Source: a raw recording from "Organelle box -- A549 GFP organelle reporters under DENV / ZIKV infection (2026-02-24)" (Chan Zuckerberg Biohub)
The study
Live A549 human lung adenocarcinoma cells, each well carrying one GFP-tagged organelle marker, are imaged in 3D every 6 h in two uninfected wells, a dengue-virus well and a Zika-virus well. The collection allows organelles and cell form to be compared across conditions.

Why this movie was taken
It is one of 9 dengue fields with this marker, all from well C2; fields may overlap and are not independent replicates. Nobody chose it for what it shows. Left panel: GFP-tagged TOMM70, marking the mitochondrial outer membrane, as a maximum projection that may not span the whole cell depth (gamma 0.7, fixed contrast; brightest parts can saturate). Right panel: label-free phase of the same field, one plane. Scale 0.352 µm per pixel. Only 4 frames, at 0, 6, 12 and 18 h after the first frame; filming began a few hours after virus was added, exact delay and dose not given. No channel reports which cells are infected. Cells can move, divide or detach unseen between frames. No correction was made for bleaching, drift or focus.

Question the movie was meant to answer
In a well given dengue virus, do the mitochondrial marker's distribution, shape or brightness, or the cells' number and form, change over 18 h, and if so how?

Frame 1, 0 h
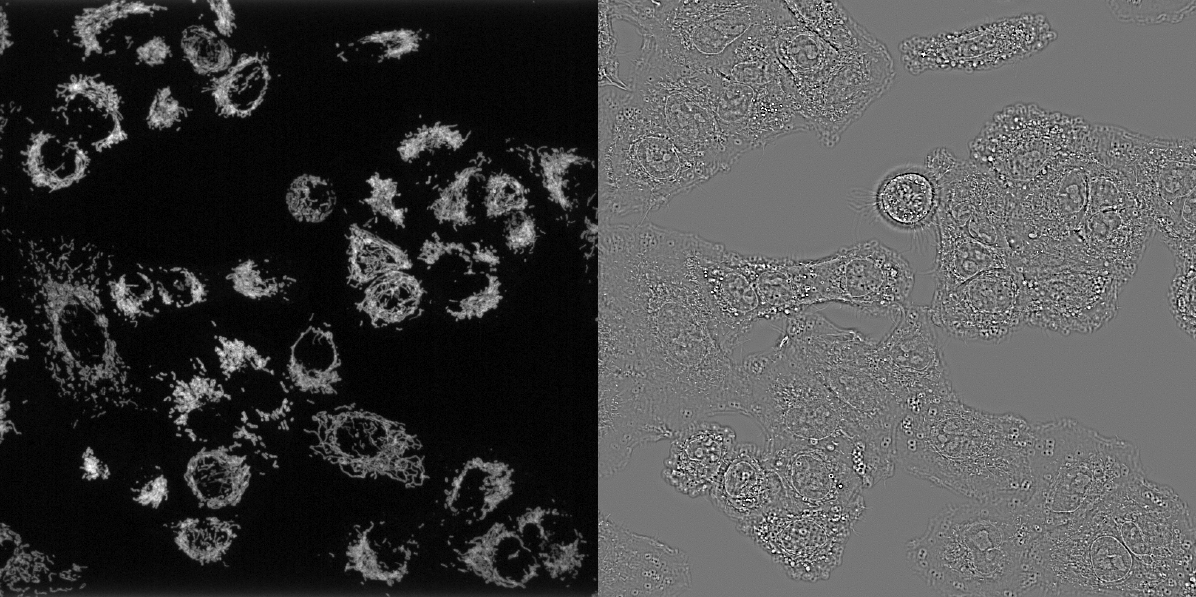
These A549 lung epithelial cells carry GFP on TOMM70, an outer-membrane receptor that receives chaperone-bound precursor proteins for import, so the signal outlines their mitochondria. Fusion and fission set mitochondrial length, while microtubule motors position the organelles. Dengue replicates on remodelled ER membranes, which contact mitochondria. In other work the virus has been reported both to elongate mitochondria, through NS4B and reduced Drp1 activity, and to cleave mitofusins, so either longer or shorter mitochondria would be plausible here. TOMM70 also helps relay antiviral signalling through MAVS.

A few hours after virus addition, most cells are spread, attached to one another in islands and apparently intact, with bare substrate between the islands. Their mitochondria gather around the nucleus, often as a crescent on one side, leaving the thin outer cytoplasm sparsely filled. The network already varies: one very broad cell scatters short mitochondria far outward, while another holds long, interwoven tubules. One rounded cell, still tethered by fine retraction fibres, has short mitochondria dispersed through its body; it is probably in mitosis, though early detachment or death is possible. Because infected cells are unmarked, this diversity cannot be assigned to dengue and serves as the baseline for later change.

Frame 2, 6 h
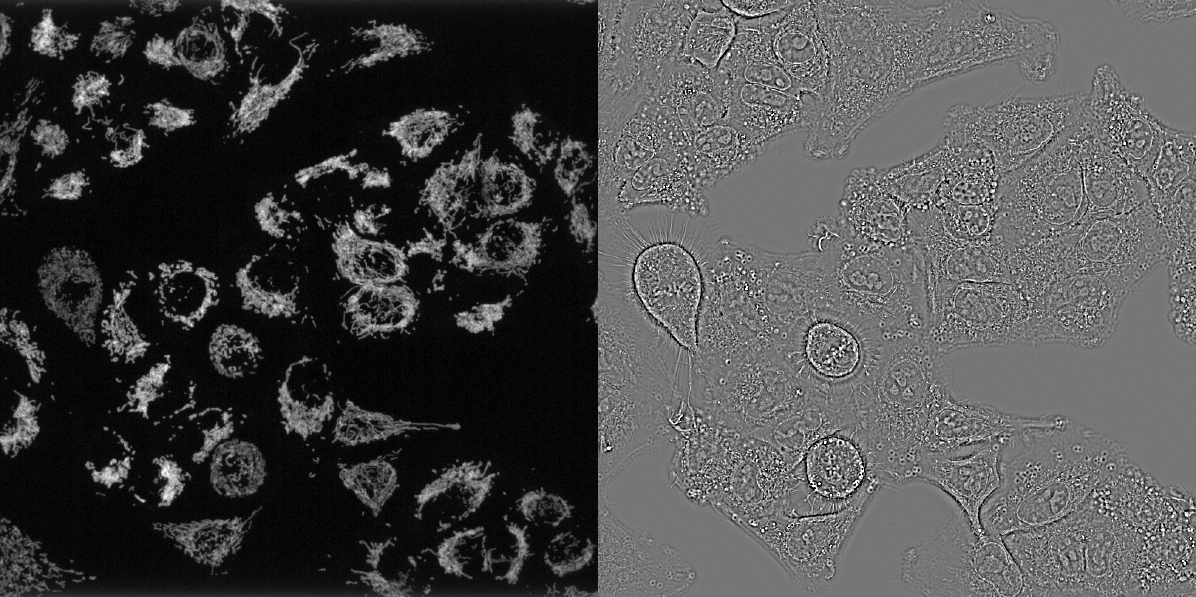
Several cells are in or near division, and the population shows no clear dengue-driven change. The very broad cell has apparently pulled in its margins and become a large teardrop tethered by many retraction fibres. A bar-like structure across its centre, where mitochondria are sparse, suggests chromosomes aligned at metaphase. Two smaller cells have also rounded within the island, their short mitochondria distributed around darker interiors. In mitosis generally, Cdk1 activates Drp1 to fragment mitochondria, which helps share them between daughters, so short mitochondria here need not be viral.

Other divisions have probably been completed unseen. The large cell that held long, interwoven tubules at 0 h is replaced by two smaller cells with equally dim, tubular networks, probably its daughters; one carries mitochondria into a long, thin process, probably along microtubules. In another island, two small cells lie with flattened nuclei pressed together, as new sisters do. The cell rounded at 0 h is gone from its site and compact, granular cells lie nearby, so it may have divided, though moving or detaching is possible.

Most interphase cells keep perinuclear networks of mixed length with similar TOMM70 brightness. Cells now cover about 79% of the field, up from 72%, without widespread loss.

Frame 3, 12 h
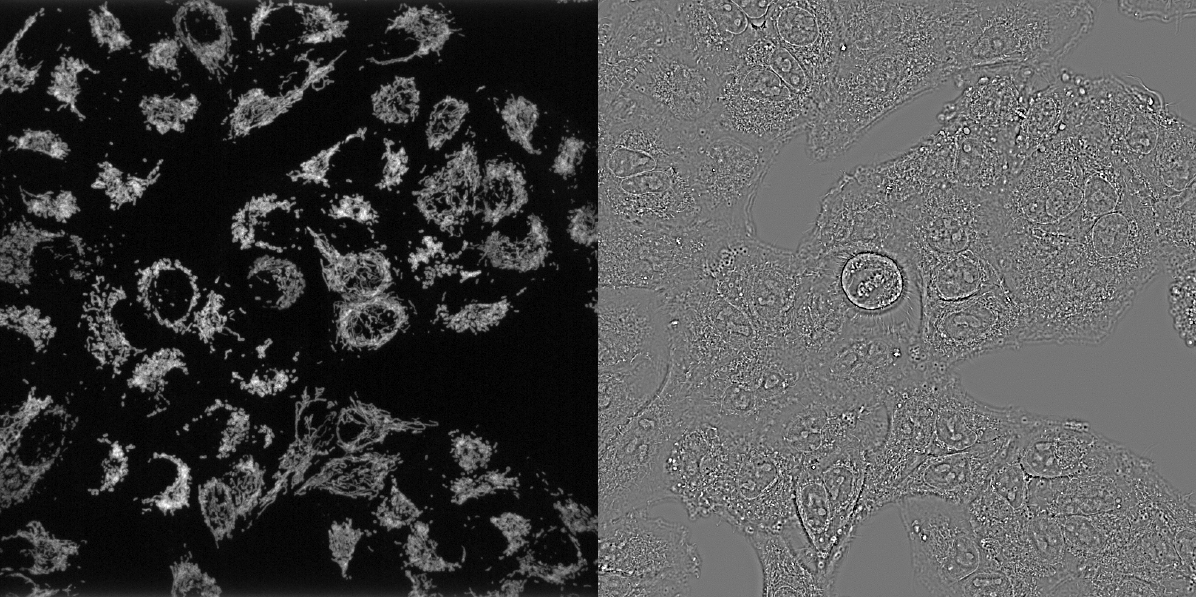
Cells keep dividing and spreading in this dengue-exposed population, and few if any have been lost. All three cells rounded at 6 h have left that state. A close pair of spread cells with tubular mitochondria now lies near the lower one's site, probably its daughters, with fusion rebuilding the network after mitosis. Near the teardrop's former place, two broad cells share its unusually dim TOMM70 signal; inherited marker level would explain this, but they lie about 70 µm apart at the field's edge, so kinship is uncertain. Islands have widened and joined across formerly bare substrate, and cover has reached about 87%.

One newly rounded cell is most likely in metaphase: a bar of material crosses its clear centre, and its mitochondria are pushed mostly to one side of it. At the top of the right-hand island, two small cells now stand where one network lay at 6 h, probably sisters, and refractile vesicles are beginning to collect around and between them.

Mitochondrial length still differs between neighbours. A flat cell apparently keeps the same perinuclear ring of short mitochondria from 6 to 12 h, too long for ordinary mitosis, while cells below hold long tubules. Stress, metabolic state or infection could sustain those short forms; without an infection marker, none can be singled out.

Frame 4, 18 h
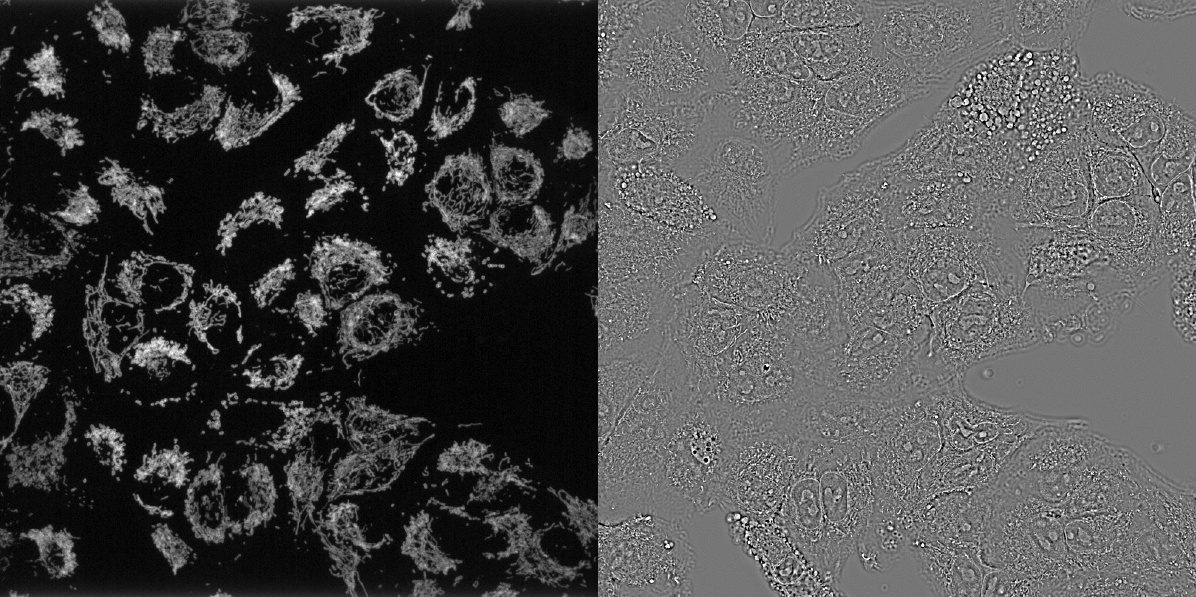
A few cells now look stressed or injured while most of the population stays spread and attached. At the free edge of the right-hand island, cytoplasm that was thick and granular at 12 h has retracted into one dense, coarsely granular body. It is held by a thin tether, leaving an almost featureless sheet and bleb-like swellings behind. Its TOMM70 signal stays bright but is broken into short pieces and dots, and a neighbouring crescent-shaped network is gone. Early death or detachment is likely, but nothing reports its cause.

The two small cells at the island's upper edge are now packed with refractile vesicles, each still holding its own TOMM70 network inside the vesicle layer. Vacuoles or lipid droplets could produce this. Dengue alters lipid turnover in other work, but similar vesicle-laden cells occur in an uninfected well of this dataset, and granular cells were already present here at 0 h, so the vesicles do not point to infection.

The flat cell with the ring of short mitochondria, and neighbours on both sides, apparently now hold longer, more connected tubules, so fusion probably came to outweigh fission. That weakens the idea of lasting damage. Elongation would suit dengue NS4B, but also ordinary metabolic change, and nearby cells keep compact, short networks.

The cell in probable metaphase at 12 h is gone; two compact cells near its site are probably its daughters.

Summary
These A549 cells continually remodel their mitochondria. Fusion and fission set length, microtubule motors place the organelles, and division shares them between daughters. TOMM70 outlined this network.

At 0 h most cells were spread in islands, with perinuclear networks ranging from short mitochondria to long tubules, and a few were already granular. At 6 h three cells were rounded with dispersed short mitochondria; the largest, tethered by retraction fibres, had a central bar suggesting a metaphase plate. The large cell with long tubules had been replaced by two smaller tubular cells, probably daughters. By 12 h all three rounded cells had left that state, one leaving a probable daughter pair with tubular networks, and islands had widened over bare substrate. One further cell was rounded with a plate-like bar, and two compact cells near its site at 18 h are probably its daughters.

A flat cell kept a ring of short mitochondria from 6 to 12 h, then it and neighbours on both sides apparently gained longer, more connected tubules by 18 h. At 18 h two small cells were packed with vesicles and one cell at an island edge had contracted with blebs, while most stayed attached.

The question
The movie answers partly: it describes change but cannot assign it to dengue. Short and long networks coexist in every frame, and TOMM70 shows no population-wide shift in mitochondrial length or perinuclear position. Cell cover rises from about 72% to 89%, and networks counted by eye from roughly 40 to the mid-50s, mostly by 6 h. Cover also rises in three uninfected fields and two other dengue fields, so growth continues in both conditions. Brightness of the lit network falls about 6% here and 10% in the other dengue fields, against 2–4% in the uninfected ones. The share of cell-covered area occupied by TOMM70 signal grows 23–33% in the dengue fields and 1–12% in the uninfected ones. That is a candidate difference, but it comes from one dengue well, whose fields may overlap, and this field began with less signal per covered area than the uninfected ones. Vesicle-packed cells also appear in an uninfected well. Impaired mitochondrial fusion in dengue-infected A549 cells was reported at 24 h in other work [PMC4696832], so the window, infected fraction and dose could all hide an effect.

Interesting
1. The flat cell's switch from short to longer mitochondria, shared with its neighbours, suggests reversible control, perhaps lower Drp1 activity through metabolism or dengue NS4B. I am moderately sure of the change, less of cell identity, and unsure of cause. Frequent imaging, phospho-Drp1 staining and viral NS3 staining in both infected and control wells would test it.

2. At the right-hand island's free edge, clumped TOMM70 at 12 h is followed at 18 h by a contracted, blebbed cell body holding short, dot-like mitochondria. Mitochondrial change might precede injury. I am fairly sure that a cell retracted, but not that it is the one with clumped mitochondria. Membrane-potential and caspase dyes with tracking would help.

3. The vesicle-packed pair, probably sisters, keeps two intact TOMM70 networks surrounded by vesicles that began to appear at 12 h. Lipid storage or vacuolation could therefore occur without gross mitochondrial breakdown, and uninfected cells can show it too. Lipid-droplet, lysosome and viral stains in 3D would distinguish these possibilities.

